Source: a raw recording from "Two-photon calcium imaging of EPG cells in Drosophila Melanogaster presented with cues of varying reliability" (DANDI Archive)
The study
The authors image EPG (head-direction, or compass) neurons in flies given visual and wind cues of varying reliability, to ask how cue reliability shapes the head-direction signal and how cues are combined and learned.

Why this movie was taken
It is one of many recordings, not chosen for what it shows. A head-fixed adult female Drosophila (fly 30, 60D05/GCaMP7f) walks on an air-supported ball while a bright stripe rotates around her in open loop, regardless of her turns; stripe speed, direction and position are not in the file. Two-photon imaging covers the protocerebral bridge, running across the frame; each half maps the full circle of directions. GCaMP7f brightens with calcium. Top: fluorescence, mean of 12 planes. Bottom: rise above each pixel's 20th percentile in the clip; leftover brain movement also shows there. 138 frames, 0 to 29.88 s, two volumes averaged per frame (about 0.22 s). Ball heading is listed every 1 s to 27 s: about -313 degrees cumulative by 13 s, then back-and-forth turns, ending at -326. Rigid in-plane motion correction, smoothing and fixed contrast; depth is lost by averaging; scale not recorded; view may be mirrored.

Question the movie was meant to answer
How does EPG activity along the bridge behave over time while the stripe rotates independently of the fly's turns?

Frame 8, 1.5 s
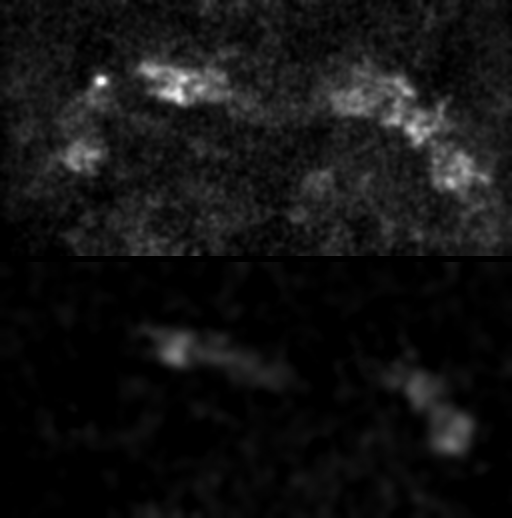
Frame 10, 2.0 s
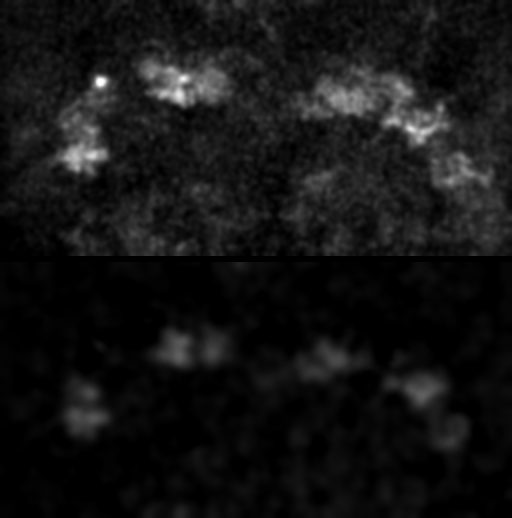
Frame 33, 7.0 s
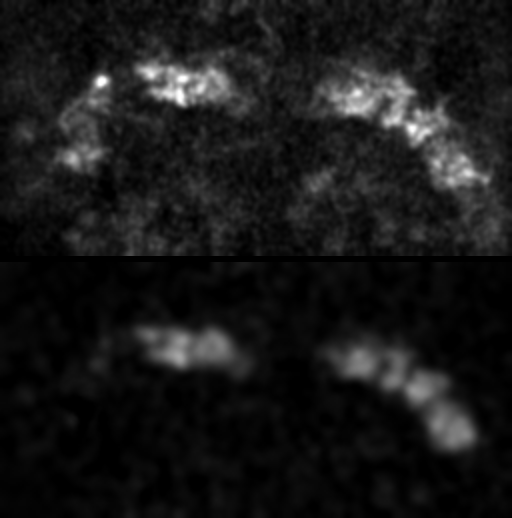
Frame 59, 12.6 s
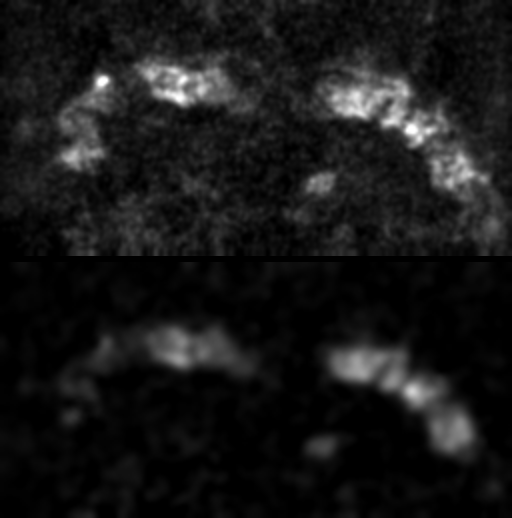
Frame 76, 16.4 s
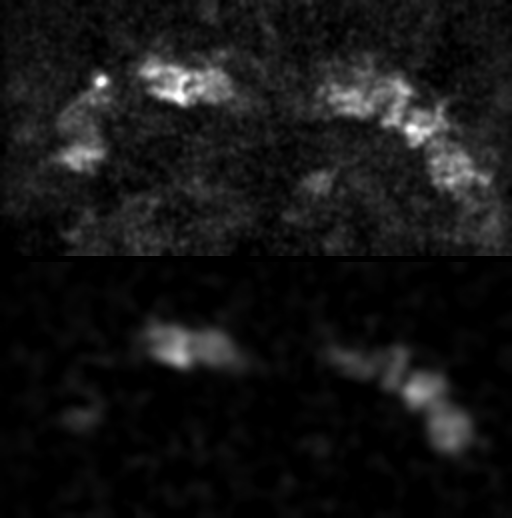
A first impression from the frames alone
Whether the compass sweeps or jumps across the wrap may depend on the fly's own turning, even though her turning does not set the pace. Seen in frames: some wraps pass through the dim innermost partner glomeruli as compact peaks (7.6, 9.4, 17.0 s). In others the partner's middle glomeruli stay lit while new peaks appear elsewhere (2.0, 15.3, about 19.1, 24.6-25.0, 26.4-26.8 s). From the listed ball heading, the 2.0 s wrap came when she had turned only about 6 degrees, the clean early wraps fell in her sustained turn up to about 13 s, and the 15.3 s wrap fell while she turned the other way. The 17 s wrap was clean as that reversal was ending, so the match is imperfect. Established: PEN neurons push the bump with self-motion and ring neurons pin it to the cue. Inference: the visual cue sets the timing, while PEN drive decides whether the bump is carried through neighbouring headings or re-formed at the cue. That would be cue combination hidden in the manner of movement rather than its speed. There are few wraps, and the sign of ball heading relative to bump direction is not established here.

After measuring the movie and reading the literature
Fly compass glides, then stalls and leaps
In one 30-second clip of one fly, the brain's compass signal followed a circling bright stripe smoothly at first and later stalled and leapt ahead on 5 of 15 laps, but whether her own turning caused the leaps could not be tested.

What could not be tested comes first. The idea that the fly's turning decides how her compass signal moves needs turning measured faster than once a second, the stripe's position, many laps, and silencing of PEN neurons. None was available, so cause and mechanism are untested.

What is seen is narrower. EPG neurons hold direction as a bump of activity, repeated in each half of the bridge. As a stripe circles, the bump keeps its pace: 15 laps at 1.91 s, each within 0.1 s of a regular clock. On 5 of the 15 laps it stalls, then leaps ahead, with old and new peaks lit together more than a simulated steady sweep allows. All 5 are among the 8 laps after 14 s; none is among the 7 before. The simulation was built from early laps, so that contrast is partly circular, and some other laps also show weak passage through the inner glomeruli. The reader's lap at 2.0 s does not pass. The image itself is stable, but two-volume averaging and slow indicator decay could make a very fast sweep look like a skip, and averaging planes hides depth drift.

Does turning match? In the same fly's wind recording, negative heading moves the bump in the direction it travels here (r about -0.8). The sign therefore suits the idea, and turning in the preceding second correlates with one lap score at -0.80 over 13 laps. The counts are less kind: 4 of 7 opposed laps leap, against 1 of 7 others. Centring the window on the lap removes the relation; differencing leaves -0.28; within late laps it is -0.21 for both scores. The heading list is nearly aliased with the stripe, so a steady 28-40 degrees could read as -7 to +39, and the labels themselves are doubtful.

Other movies do not rescue it. The same fly with a slow stripe stalls and steps twice during suitable turns, but one stripe period apart, two peaks are supported only once, and similar turning elsewhere gave no reversal. Neither of the 2 movies tested shows a correlation with turning.

Sliding and jumping are described for this bump in the bridge model of PMC5306390, and a moving cue with self-motion input is modelled in PMC11365315. The source has open-loop trials, with no such sorting in the text read. What is left as new is one fly switching between both manners under one regular stripe. A change in state or cue locking is the likeliest account, at about 45%; turning as the switch stands near 18%.

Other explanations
1. Self-motion (PEN) drive decides sweep or leap: about 18%. For: sign; rank correlation; in rec_15981931 the two clearest reversals (+58, +40 deg/s) come during turns in the predicted direction. Against: counts and tests above; in rec_15981931 similar or faster turning near 9-10 s (up to about -120 deg/s) and 20-21 s (about -80 deg/s) gave no reversal. No PEN recording.
2. State, cue locking or time in trial: about 45%. For: grouping around 14 s and amplitude. Against: 17.26 s is near-clean and 28.73 s partly recovers; minimum PV is not correlated with time (rho -0.25, p=0.41), though old-peak activity at the wrap is (0.63, p=0.02).
3. Stripe-position effect (missing panel on the fly's right, taped back, uneven visual drive): about 22%. For: events one stripe period apart in rec_15981931. Against: predicts leaps on every lap; early laps lack them, so it must combine with 1 or 2.
4. Imaging or projection as the whole cause: about 10%. Averaging two volumes plus indicator decay could turn a fast continuous catch-up into two lit peaks; the simulation rejects this only for a steady sweep. Averaging 12 planes hides slow depth drift; cropping of the right outer end and dim inner glomeruli leave gaps. These do not explain the stall itself unless depth changed.
Other: about 5%.

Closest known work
Nearest opened: PMC5306390, a spiking model of the bridge in which the bump slides or jumps to a new cue, listed as a known behaviour after Seelig and Jayaraman 2015. Same: two modes of movement. Differs: no dependence on the animal's turning in the passages read.
PMC11365315 (opened): model combining a moving external cue with a self-motion shift input, and averaging versus winner-take-all. Differs: model; no lap-by-lap classification in the passages read.
PMC5440168 (opened): P-EN neurons move the E-PG bump with turning; cue jumps can reset it. Differs: mostly darkness.
PMC12321575 (source, opened): cue conflict and weighting.
PMC4704792: tried, not in the open collection. Kim et al. 2017 (Science): known from citations only; by recollection it compares flow and jump, a lead and not a test.
Left as new: only that both modes occur on successive laps of one regular stripe in one fly; the proposed dependence on turning is untested.

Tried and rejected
An iterative preferred-phase estimate collapsed to one value; a Fourier-based one replaced it. Wrap times from unwrapped phase missed leap laps, so rise times of the new peaks were used. Sampling-phase beat and in-plane motion were rejected. Indicator decay and two-volume averaging were rejected for a steady sweep only, not for a fast catch-up. Turning speed regardless of sign: no relation to PV minimum or overlap; only outer-peak activity gave nominal p=0.04. Fly 63: wraps not sortable. No further analysis calls remained for this revision; counts were re-tallied from existing outputs.

